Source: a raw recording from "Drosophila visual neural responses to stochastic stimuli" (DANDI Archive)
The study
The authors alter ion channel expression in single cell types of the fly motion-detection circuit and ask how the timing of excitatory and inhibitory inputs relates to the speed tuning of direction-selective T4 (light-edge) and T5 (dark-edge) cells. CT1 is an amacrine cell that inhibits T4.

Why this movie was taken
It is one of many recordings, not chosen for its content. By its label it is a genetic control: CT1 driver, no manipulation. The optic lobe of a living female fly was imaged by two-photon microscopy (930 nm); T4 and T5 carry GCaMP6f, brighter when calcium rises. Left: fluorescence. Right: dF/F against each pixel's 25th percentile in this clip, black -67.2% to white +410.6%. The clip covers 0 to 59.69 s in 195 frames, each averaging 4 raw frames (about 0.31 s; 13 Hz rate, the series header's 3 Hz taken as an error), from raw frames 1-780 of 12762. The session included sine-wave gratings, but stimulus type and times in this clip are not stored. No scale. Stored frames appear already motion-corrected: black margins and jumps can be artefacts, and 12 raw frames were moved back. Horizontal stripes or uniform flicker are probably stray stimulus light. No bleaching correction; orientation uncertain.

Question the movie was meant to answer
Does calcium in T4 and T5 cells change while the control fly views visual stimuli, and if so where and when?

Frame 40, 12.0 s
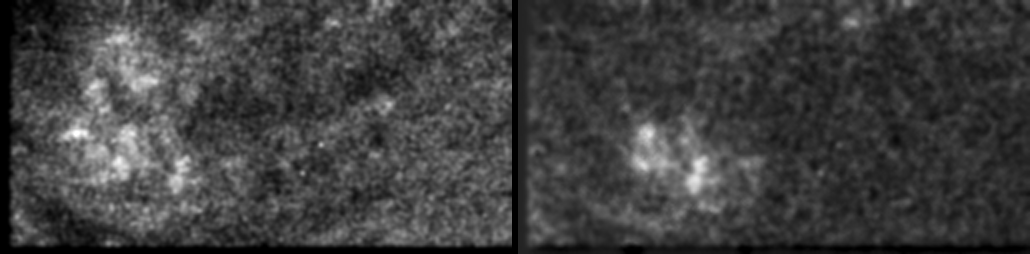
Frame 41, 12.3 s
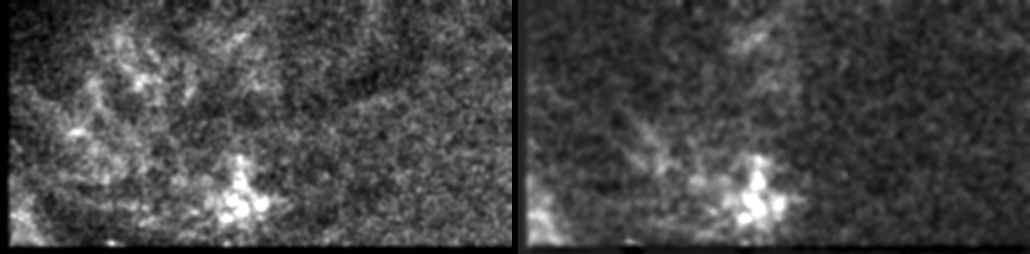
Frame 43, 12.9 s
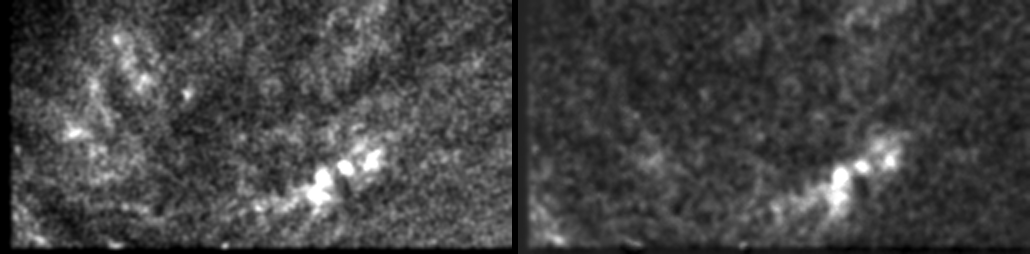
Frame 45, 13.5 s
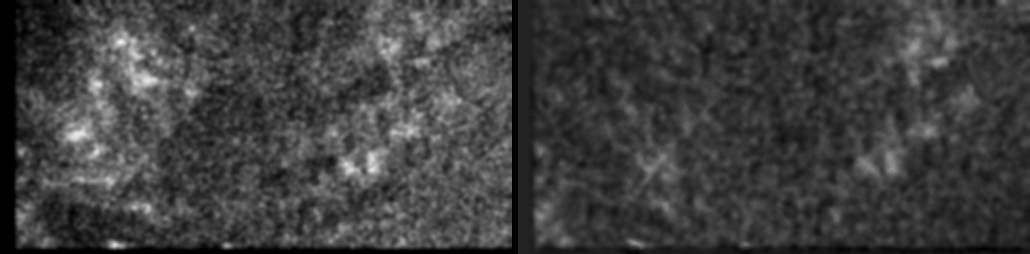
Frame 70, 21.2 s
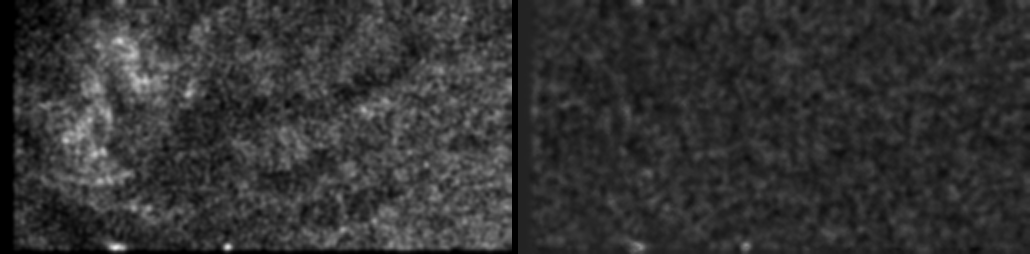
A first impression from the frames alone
Direction of the calcium wave goes with the strip that carries it. Seen: both waves running away from the resting-bright clumps (about 11.7-13.5 and 24.3-25.5 s) use the strip farther from the unlabelled one. Both waves running toward them (32.6-35.4 and 46.2-47.7 s) use the strip bordering it. The resting-bright clumps move far less than this offset. Established: T4/T5 axons of opposite preference end in adjacent lobula plate layers. Inference: an unmarked field may show two opponent layers, each mapping the same visual axis and silent when the other is active. That would allow direction selectivity to be read without the stimulus record. With two waves per direction, a depth change between the pairs remains possible.

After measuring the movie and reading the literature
Two parallel nerve layers, one per wave direction
In all six control flies examined, four calcium waves each kept to one rule: rightward waves were strongest in one strip of motion-sensing nerve fibres and leftward waves in the strip beside it, as the known layers for opposite motion directions would predict.

Two tests that would settle the cause could not be run: there is no stimulus record or layer marker, and no depth series or clip with a different wave order. What follows is a firm pattern with an inferred cause.

T4 and T5 cells report moving light and dark edges, and their axons end in four lobula-plate layers, each preferring one direction (established; PMC5582866). The first reader saw two waves running right on one strip and two running left on the strip above it, in one control fly.

The pixels confirm it. Opposite waves are displaced by 29 and 25 pixels, same-direction waves by 3 and 5. Strips drawn on one pair of waves predict the other pair, in both directions of the test. One rightward wave, at about 25 s, is strong over only part of its strip.

Five other control flies, viewing waves at nearly the same times, agree: 24 of 24 waves travel in the expected direction, and 12 of 12 held-out strip tests agree each way round. One of the 24 misses significance in the column test (p 0.052). Quiet windows through the same pipeline give at most 0.18, so averaging and maximum projection do not create the pattern.

Several measurements count against a clean reading. The non-preferred strip is not silent, reaching 0.82 against 1.00 in one fly. Rightward waves always come first, so order and direction are confounded. In three flies the resting structure changes somewhat between the early and late waves (similarity down to 0.77-0.91), so depth change cannot be ruled out there. In the other three it stays at 0.94-0.98 and the strips separate equally well; sideways displacement is at most 0.5 pixel in all six. Six flies would have to drift alike. The check that other structures stay in place is clear only in the main movie and mixed elsewhere.

A second grouping appears in five of six flies: the first and third waves light a lower-left structure that the others hardly touch. Edge polarity would fit, but is untested.

The best explanation is two adjacent retinotopic lobula-plate layers with opposite preferences, swept by moving edges. Other laboratories begin T4/T5 recordings with such edges. Which pair of layers this is remains unknown. The source paper's text could not be opened, and the readable abstract does not mention it. Direction maps by layer are published. The finding is real and repeatable but ordinary; all that is left as new is a practical way to read wave direction without a stimulus log.

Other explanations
1. Depth or lateral change between the early and late pair. Not excluded by a direct test: no depth series, and no later clip in which the order differs. For it: similarity of quiet structure between the early and late epochs falls to 0.86-0.91 in rec_15982992, 0.77 in one block of rec_15982781 and 0.79-0.81 in rec_15982625 (within-epoch 0.94-0.99). The unshifted-structure control also fails in rec_15982625 (21 px) and rec_15982426 (-17 px), probably because strip tissue enters the box. Against it: lateral displacement of quiet structure is at most 0.5 px in all six flies; similarity stays 0.94-0.98 in main, rec_15983051 and rec_15982426, where the strips separate just as well; drift would have to go the same way in six flies. About 5%.
2. Strips divide by edge polarity, not direction. Against: both strips show opposite travel, and B with D versus C with E form a second grouping that cuts across the strips, by lower-left activity in 5 of 6 flies (rec_15982992 is the exception: B 0.58, C 0.52, D 0.57, E 0.26). Polarity itself is untested. About 4%.
3. Spontaneous waves or stray light. Against: time-locked in six flies and spatially confined. Under 1%.
4. Processing. Averaging four frames, dF/F and maximum projection cannot by themselves give opposite travel on separate strips: order is read from single averaged frames, and quiet windows through the same pipeline stay at or below 0.18. Registration shifts averaged at most 2.2 px per wave, far below the offset. Under 1%.

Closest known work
Nearest: PMC5582866 (opened): pixel-wise direction maps across all four lobula plate layers and direction selectivity per layer, with gratings and ON and OFF edges. Same: one preferred direction per layer. Differs: known stimulus; the passages read do not describe travelling waves.
PMC5047565 (opened): cardinal grating directions activate specific lobula-plate sublayers in T4/T5 terminals. Differs: GCaMP5, gratings.
PMC8769539 (opened): T4/T5 GCaMP6f retinotopic tuning maps, adjacent layers oppositely tuned, terminals found from ON and OFF edges in four directions. Differs: known stimuli.
PMC13211874 (opened): T4/T5 recordings begin with ON and OFF edges in four directions; a likely, unproved model for these clips.
Left as new: only that wave direction and strip can be paired without the stimulus log in these archived clips.

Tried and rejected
Waves A (frames 28-37) and G (188-195) barely enter the strips (0.25 and 0.22; 0.17 and 0.11). Whole-strip vertical correlation fails in rec_15982781 (fit at the -45 px limit), so column peaks were used (C-E mostly 19-45 px). The upper structure's zero offset holds in main only; in the other flies its correlation is poor or the best shift is large. Column peaks outside the common x range scatter. Automatic onset frames were too threshold-dependent. Not testable: depth, stimulus identity, later raw frames.

